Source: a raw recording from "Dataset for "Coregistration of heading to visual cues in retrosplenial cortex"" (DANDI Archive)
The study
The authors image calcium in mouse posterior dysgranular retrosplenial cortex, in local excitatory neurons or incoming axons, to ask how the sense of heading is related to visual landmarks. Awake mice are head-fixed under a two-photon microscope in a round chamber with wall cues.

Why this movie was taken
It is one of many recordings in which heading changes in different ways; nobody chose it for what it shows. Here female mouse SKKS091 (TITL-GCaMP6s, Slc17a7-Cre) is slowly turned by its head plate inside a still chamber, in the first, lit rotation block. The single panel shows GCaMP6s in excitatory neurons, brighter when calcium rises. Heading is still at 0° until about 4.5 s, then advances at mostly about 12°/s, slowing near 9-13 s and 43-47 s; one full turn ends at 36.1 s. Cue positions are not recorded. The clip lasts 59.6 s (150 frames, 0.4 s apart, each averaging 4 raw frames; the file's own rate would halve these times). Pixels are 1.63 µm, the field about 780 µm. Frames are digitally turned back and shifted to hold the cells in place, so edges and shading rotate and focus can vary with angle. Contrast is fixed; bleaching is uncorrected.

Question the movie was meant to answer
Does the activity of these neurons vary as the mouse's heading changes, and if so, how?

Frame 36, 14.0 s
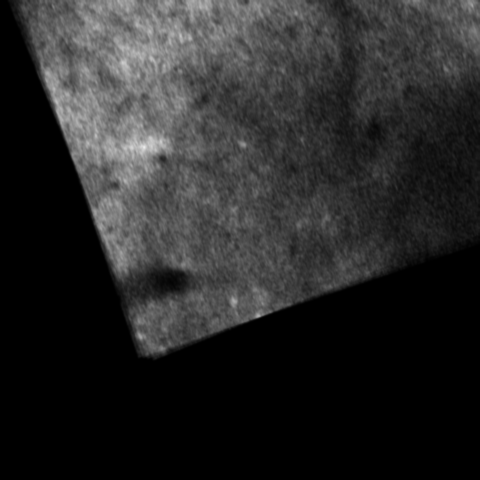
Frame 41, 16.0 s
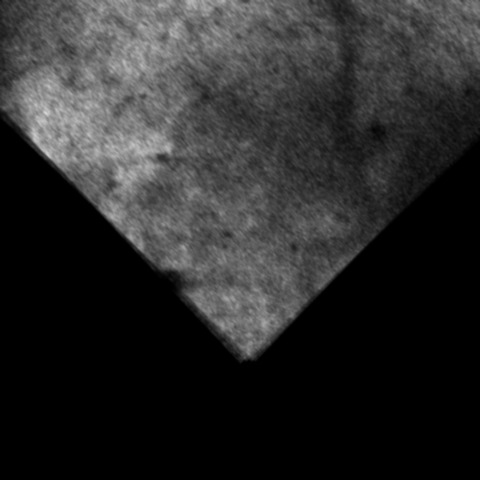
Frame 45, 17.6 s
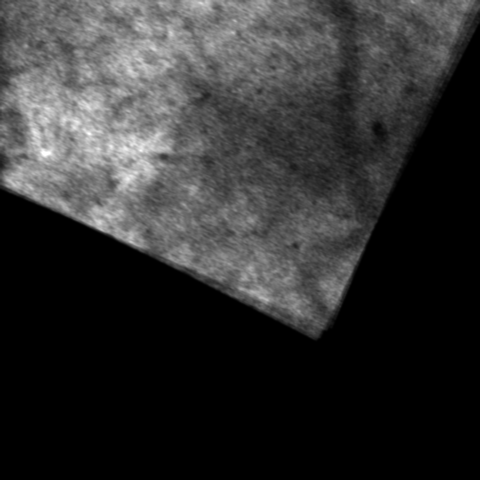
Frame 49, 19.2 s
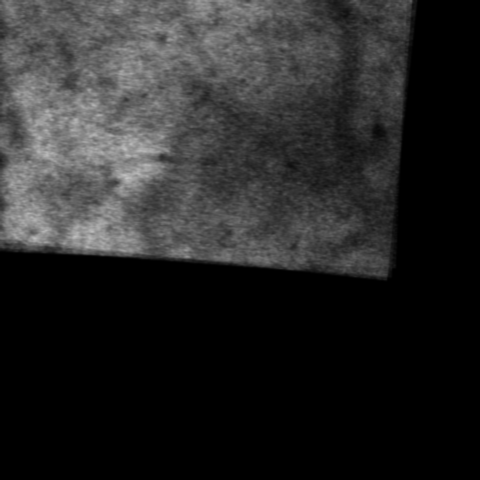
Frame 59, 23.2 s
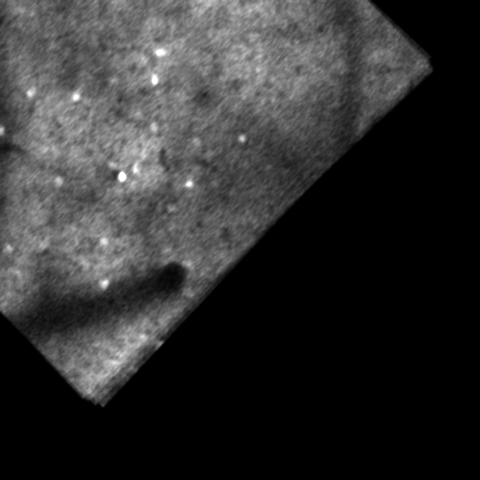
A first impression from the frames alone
The soma-poor sector seems to begin and end later in rotation angle on lap 2. Seen: at about 104° of tissue rotation on lap 1 (13.6 s) almost no somata remain, but at about 108° on lap 2 (42.4 s) several are still visible, including the pair at the vessel's rounded end. On return, several bright somata are present near 210° on lap 1 (22.0 s) but only a few near 214° on lap 2 (54.4 s). The mid-field exchange falls near 250-255° on lap 1 (25.2-25.6 s) and near 264-274° on lap 2 (58.4-59.2 s). At about 239° (24.4 and 56.4 s) the bright sets differ strongly. Inference: the proposed depth shift is not locked exactly to angle. A uniform axial drift would lengthen or shorten the sector rather than move both ends the same way, so a changing tilt, mechanical lag, or partly different firing may be involved. The angles are rough edge readings.

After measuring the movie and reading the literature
Cells return later on the second turn
In one recording of a mouse turned twice under the microscope, cell bodies came back into view roughly 10-20 degrees later on the second turn while their disappearance shifted by no more than measurement error, most likely because the mount did not bring the brain back to exactly the same position and depth.

The test that would settle this, matching frames to a z-stack, could not be run. What follows concerns one movie and one pair of laps; the change of depth is inferred.

The mouse is turned under a fixed microscope, and for about a third of each turn almost no cell bodies are visible. The reader thought this sector began and ended later on the second turn. I checked each end.

The sector comes with turning the head: in a chamber-rotation movie of the same mouse and apparently the same field, somata stay at 52-78 per 100,000 pixels, while here they fall to zero.

The reader's angles are sound, but lap 2 is misregistered by 8-14 px, so fixed-coordinate comparisons mislead, including my first ones.

The end of the sector is later on lap 2. With somata masked, 10 of 10 frames from 230° onward match an earlier lap-1 angle, by 4° growing to 12-18°, and each interleaved half of the field agrees. Those frames are consecutive, so they are one event. Cells active on both laps return later in 23 of 34 cases and earlier in 8.

The start is not clearly later. At one threshold cells vanish later in 17 of 44 and earlier in 20; at the stricter one, later in 16 of 26 and earlier in 6. Structure at 100-125° is 2-6° later in 5-6 of 6 frames. A small delay is possible, but the method scatters by ±4° even within one lap.

Because structure lags with the cells at exit, an incomplete mechanical return or late axial drift is the best account, about 75%. Several results weaken it. The unexplained movement of tissue against the scan edges is greatest near 113-141°, not at exit. Overlap of active cells at exit is no better than chance, 34 against 38 expected, so firing may also differ. The top half shows the raw exit lag in only 7 of 10 frames.

The reader's idea that focus is not locked exactly to angle is supported; that both ends move alike is not established; and drift that begins late in lap 2 is not excluded. Averaging (about 5° per frame) and imperfect de-rotation could produce the apparent entry shift, but do not readily produce the exit delay.

Logged heading also slips 28-30° behind the picture at 9-13 s; it is equal on both laps at exit.

The source passages read do not report this. Axial-motion artefacts are known (PMC7318612). This is an imaging caution, not a biological finding.

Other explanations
1. Fixed angular lag or backlash (same shift everywhere). Needs a constant offset. For: entry leans later in 16 of 26 cells at threshold 0.5 and in 5-6 of 6 structure frames at 100-125°. Against: about 0° at 160-230°, +12 to +18° at 266-284°. About 5%.

2. Uniform axial drift towards shallower planes, present before entry. Predicts earlier entry and later exit. For: late exit; rec_16005716 loses somata over time (89 to 34). Against: entry is 0 to +6°, not earlier, although a small negative value lies within the ±4° error. Drift starting late in lap 2 fits. About 15%, counted within the mechanical 75%.

3. Firing differences as sole cause. For: cell overlap at exit no better than chance, shifts scattered from -40 to +60°. Against: masked structure lags in 10 of 10 frames. About 20%; as a contributor, likely.

4. Heading-locked firing. In this file logged heading falls 28-30° behind the picture at 9-13 s and stays there; rec_16005683 and rec_16005718 stay within about 3° after the start, rec_16005716 departs by up to 8°. The offset is about equal on both laps at exit, so it cannot cause that delay. It could affect entry before about 90°; that test was uninformative below 60°.

5. Processing. Four raw frames are averaged over 0.4 s (about 5° of turn) and de-rotation left 8-14 px of misregistration. These could have produced the apparent entry shift and the poor fixed-coordinate matches. Averaging is the same on both laps and speed at 196-240° nearly so (12.2 and 11.9°/s), so neither readily gives 12-18° at exit.

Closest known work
Nearest opened: PMC7318612 (passages). Micron-scale z-motion during locomotion creates false signals in single-plane two-photon imaging, corrected with dye-filled vessels. Same: axial motion mimics activity and vessels reveal it. Differs: synapses, locomotion, no rotation. What is left as new is only a description of angle-dependent lap mismatch in this file.

PMC10082791 (opened): same experiment; in-plane de-rotation and ROI matching, no lap-dependent axial mismatch found in the passages read.

PMC9088923 and PMC5559509 (not opened, abstracts only): motion in awake two-photon imaging in general.

Voigts and Harnett 2020 (ref 66) and Hennestad et al. 2021 (ref 67), cited by the source for rotating mounts, were not found in the search, so whether they report axial wobble is unchecked.

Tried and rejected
- Correlation with a ±4 px shift search: laps are misregistered by about 10 px. Replaced by a check.
- Per-cell comparison at fixed coordinates: negative pattern correlations for the same reason. Replaced by a check.
- Shallow and deep template index: templates share frames with the data; used only for counts.
- Whether early lap-2 soma patterns follow heading or picture angle: clear zero-offset peak only at 60-95°.
- rec_16005718 edges unreadable after about 35 s; logged heading used.
- Spatial halves: bottom and top halves give erratic raw offsets at entry (-20 to +6° and -18 to +2° between 75 and 125°), so entry values from halves are unreliable.
- Z-stack matching: not possible.

